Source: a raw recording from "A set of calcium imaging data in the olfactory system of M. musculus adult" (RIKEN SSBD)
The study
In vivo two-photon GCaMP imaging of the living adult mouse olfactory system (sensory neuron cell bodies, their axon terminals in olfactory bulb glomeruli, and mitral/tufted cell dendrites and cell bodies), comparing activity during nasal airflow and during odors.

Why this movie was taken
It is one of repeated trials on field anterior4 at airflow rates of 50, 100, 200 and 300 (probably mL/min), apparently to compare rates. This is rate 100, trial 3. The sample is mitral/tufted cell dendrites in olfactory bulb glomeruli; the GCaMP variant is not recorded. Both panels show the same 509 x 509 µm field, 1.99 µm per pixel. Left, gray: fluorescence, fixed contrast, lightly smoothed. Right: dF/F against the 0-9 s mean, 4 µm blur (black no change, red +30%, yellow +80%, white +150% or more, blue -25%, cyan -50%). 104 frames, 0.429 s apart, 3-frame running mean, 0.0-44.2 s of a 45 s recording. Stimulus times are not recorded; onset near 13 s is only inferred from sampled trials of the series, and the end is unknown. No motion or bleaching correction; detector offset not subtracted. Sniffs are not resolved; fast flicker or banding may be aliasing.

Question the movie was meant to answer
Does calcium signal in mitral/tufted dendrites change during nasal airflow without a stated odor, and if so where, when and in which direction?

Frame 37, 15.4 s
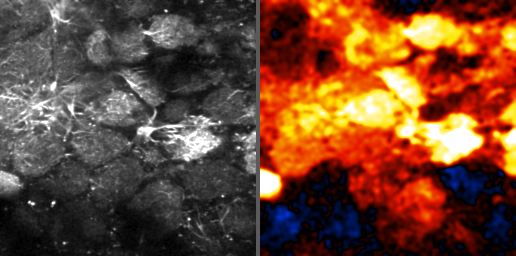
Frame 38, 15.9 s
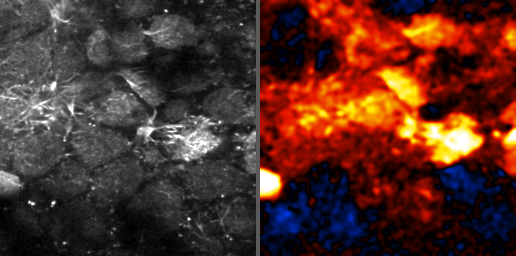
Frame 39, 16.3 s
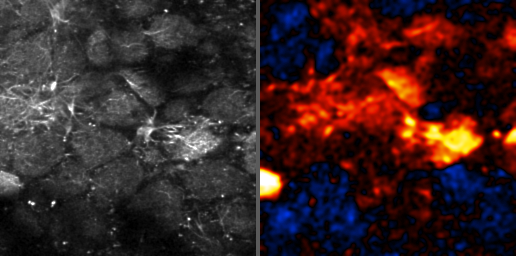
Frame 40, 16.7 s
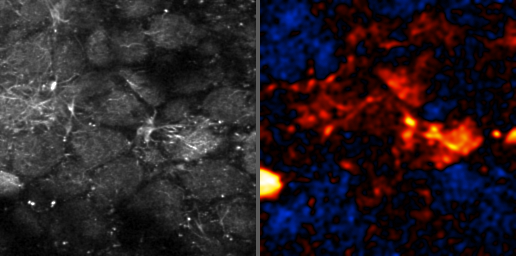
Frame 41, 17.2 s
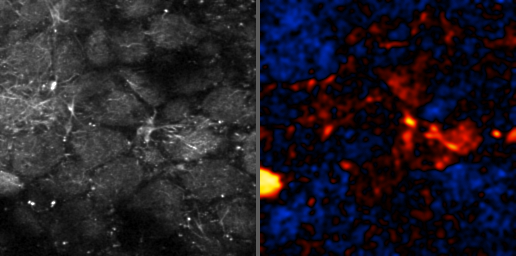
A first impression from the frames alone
Glomeruli active after airflow are largely those that were weakly driven or first below baseline during it. Frames: between about 14.6 and 16.3 s the first low patches lie at or close to these glomeruli, while others are still strongly excited. The glomerulus-sized activations after about 23 s then occur in the same set: the corner and the one below the target at 24-33 s, the lower one at 36.9-43 s, and the wedged and upper ones at 37-44 s. The strongest responders (branching cell's target, central and elongated glomeruli) stay quiet after about 25 s. The notes treat these glomeruli one by one and do not compare the two maps. Inference: the late map may be partly the complement of the evoked map, through rebound from inhibition, depression of the strongly driven tufts, or competition among glomeruli. The pairing was noticed afterwards and only a handful of glomeruli contribute.

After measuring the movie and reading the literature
One glomerulus dims with airflow, then rebounds
Brain input units weakly driven by airflow did not reliably become the active ones afterwards (the pattern was clear in 2 of 6 recordings), but one of the 29 units measured dimmed during airflow and brightened at about its presumed end in 6 of 6 recordings.

First, what is missing: there is no stimulus or breathing record, no no-airflow control and one field of one mouse. Cause is untested.

When air passes through the nose most glomeruli here light up for two to three seconds. The first reader saw that those active later seemed to be those weakly driven or first below baseline, and suggested a complement of the evoked map.

In the original movie the pairing is partly real: over 29 glomeruli evoked size and late calcium correlate at -0.52. The corner and below-target glomeruli dip and rise near 24 s. But the lower, wedged and upper ones were not clearly below baseline early, and were active at 37-44 s. Against the level just before airflow the correlation for 25-31 s vanishes (+0.03).

The rule is significant in 2 of 6 movies. The evoked map repeats almost exactly (mean rho 0.97), the late map hardly (0.18). Glomeruli more variable afterwards were already more variable before (0.82); removing that leaves evoked size and late variability nearly unrelated over six trials (-0.09), though not in every single trial. Weakly driven glomeruli do recover from an undershoot at 19-25 s, but towards baseline and not at one sharp moment.

One thing repeats. The corner glomerulus falls by 0.17-0.26 from its level just before airflow and then steps up by 0.31-0.61 in 6 of 6 movies, at rates 50, 100 and 200. Its largest step anywhere is centred at 22.7-24.4 s every time; no other of 29 ROIs does this in more than four. In the 200 movie sustained responses fall by half at 23.6-24.5 s, which dates the probable end of airflow. Clipping, nearby bright spots and the common step do not explain it.

Limits on this: it clearly exceeds every pre-stimulus frame in only 4 of 6 movies, and ends below baseline in two. In those it is closer to recovery than rebound. Overshoot varies while suppression is nearly constant, so depth alone does not set it. Inhibition from the left-edge neighbor alone fits poorly, since in the 50 trial the corner stays low when that neighbor is nearly back.

Nearest known is PMC3578271: OFF responses and rebound after odor inhibition in mouse juxtaglomerular neurons. Tufted-cell rebound is assumed in a plume study; reduced glutamate input and offset sniffing are alternatives. What remains new is a mitral/tufted example with airflow, in one glomerulus.

Conclusion: the complement map is not supported; one reproducible airflow-suppressed, offset-stepping glomerulus is. The source paper could not be read.

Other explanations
A. Late map is the complement of the evoked map (competition, depression, general rebound).
For: -0.52 in 100_3, -0.49 in 200_2; partial on pre-stimulus SD -0.57 and -0.44.
Against: 4/6 movies not significant, two of them positive; trial means -0.26 (p 0.18, four) and -0.23 (p 0.23, six). Late map poorly repeatable (pairwise rho 0.18), evoked map highly (0.97). Likelihood 0.1.

B. Weakly driven glomeruli recover slowly from a shallow undershoot.
For: step at 23.6 s vs evoked size rho -0.57, p 0.003, without 200_2 and four special ROIs. The all-ROI six-trial value, -0.90, is inflated by decay in 200_2.
Against it being offset-locked: -0.47 to -0.58 also with centres at 19.5-22 s; gone from 28 s. Likelihood as contributor 0.6.

C. Inhibition of the corner by the adjacent left-edge glomerulus, which stays on through airflow.
For: proximity and opposite step.
Against: in 50_4 the left-edge level is 0.17 at 20.5-22.5 s while the corner is still -0.29; it is 1.80 in 200_2 without deeper suppression. Suppression relative to just before airflow is nearly constant (-0.17 to -0.26). Likelihood 0.15.

D. Loss and return of tonic sensory input, or altered breathing at offset. Needs input imaging and breathing traces; cannot be tested here. 0.4.

E. Artefact. For the corner unlikely: local, 6/6, two focal planes, no clipping, bright spots nearly flat. Focus change is plausible for the broad fall in 50_4, and ringing after 30 s in 100_3 is motion.

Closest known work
PMC3578271 (opened passages), nearest: mouse juxtaglomerular neurons in vivo show OFF responses to odor end, and 4/7 odor-inhibited cells rebounded above prestimulus firing. Same: suppression, then an increase at offset whose size varies. Left as new: a mitral/tufted glomerulus rather than single juxtaglomerular cells, and airflow without stated odor.
PMC8127944 (opened passages): mitral/tufted glomeruli; response window extends 1 s past the plume because inhibition can induce rebound in tufted cells. Odor plume, no complement map in the passages read.
PMC8059884 (opened passages): suppressive mitral/tufted calcium responses nearly always come with suppressed glutamate signal. Supports the loss-of-input rival; odor stimulus.
PMC3610170 (opened passages): sniff bursts at odor offset give apparent responses; supports the breathing rival.
PMC3027679 (opened passages): rat M/T cells tested with deodorized air at several rates; no offset rebound in the passages read.
PMC11908152 (opened, no match for offset, rebound or airflow).
PMC12506969 (abstract only): airflow discrimination and the bulb inhibitory network.
PMC3166066 (abstract opening only): source of spontaneous bulb activity.

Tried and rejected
Tests that could not be run: breathing and stimulus traces, sensory input imaging, inhibition block, different airflow durations, a no-airflow trial, other animals, 300 rate.
Tests against the finding: early level vs late mean is -0.52 in the main movie but -0.11, +0.09, -0.03, -0.40 (p 0.03) and +0.38 elsewhere; permutations of trial means give p 0.17-0.38 for it and 0.18-0.23 for evoked vs late mean; excluding corner, below-target and dim lower weakens it to -0.20 and -0.16.
Tests for the finding: evoked vs late SD is -0.51 over the four 100 trials (p 0.004), but the same relation exists before airflow (-0.44).
Tests against my reading: corner depth below the 1.2-9 s baseline is only -0.03 in 100_2; overshoot fails in 50_4 and is marginal in 100_1. The dim lower glomerus exceeds its sham maximum in 3/6, upper-left texture in 4/6 with small steps up to 0.11, and the latter's best step is near offset in 4/6, so the corner is not strictly the only one recovering then. The corner was singled out after looking at 29 ROIs; its 6/6 survives that, but the choice was not preregistered.
Wedged-glomerulus peaks fall at 37.8-44.2 s in 6/6; noticed afterwards, and only 2/6 exceed its pre-stimulus maximum by more than 0.15, so not claimed.
Processing: the 3-frame mean blurs timing by about 0.4 s and cannot make a local dip and step. dF/F exaggerates dim glomeruli such as the corner, but raw steps are 6.6-12.6 units against -0.1 to 1.0 in the ring. The supplied dF/F panel shows the same order, plateau below pre below post, in 6/6, though post only just above pre in 50_4. Two slightly different focal planes; hand ROIs.
A check was a failed script.

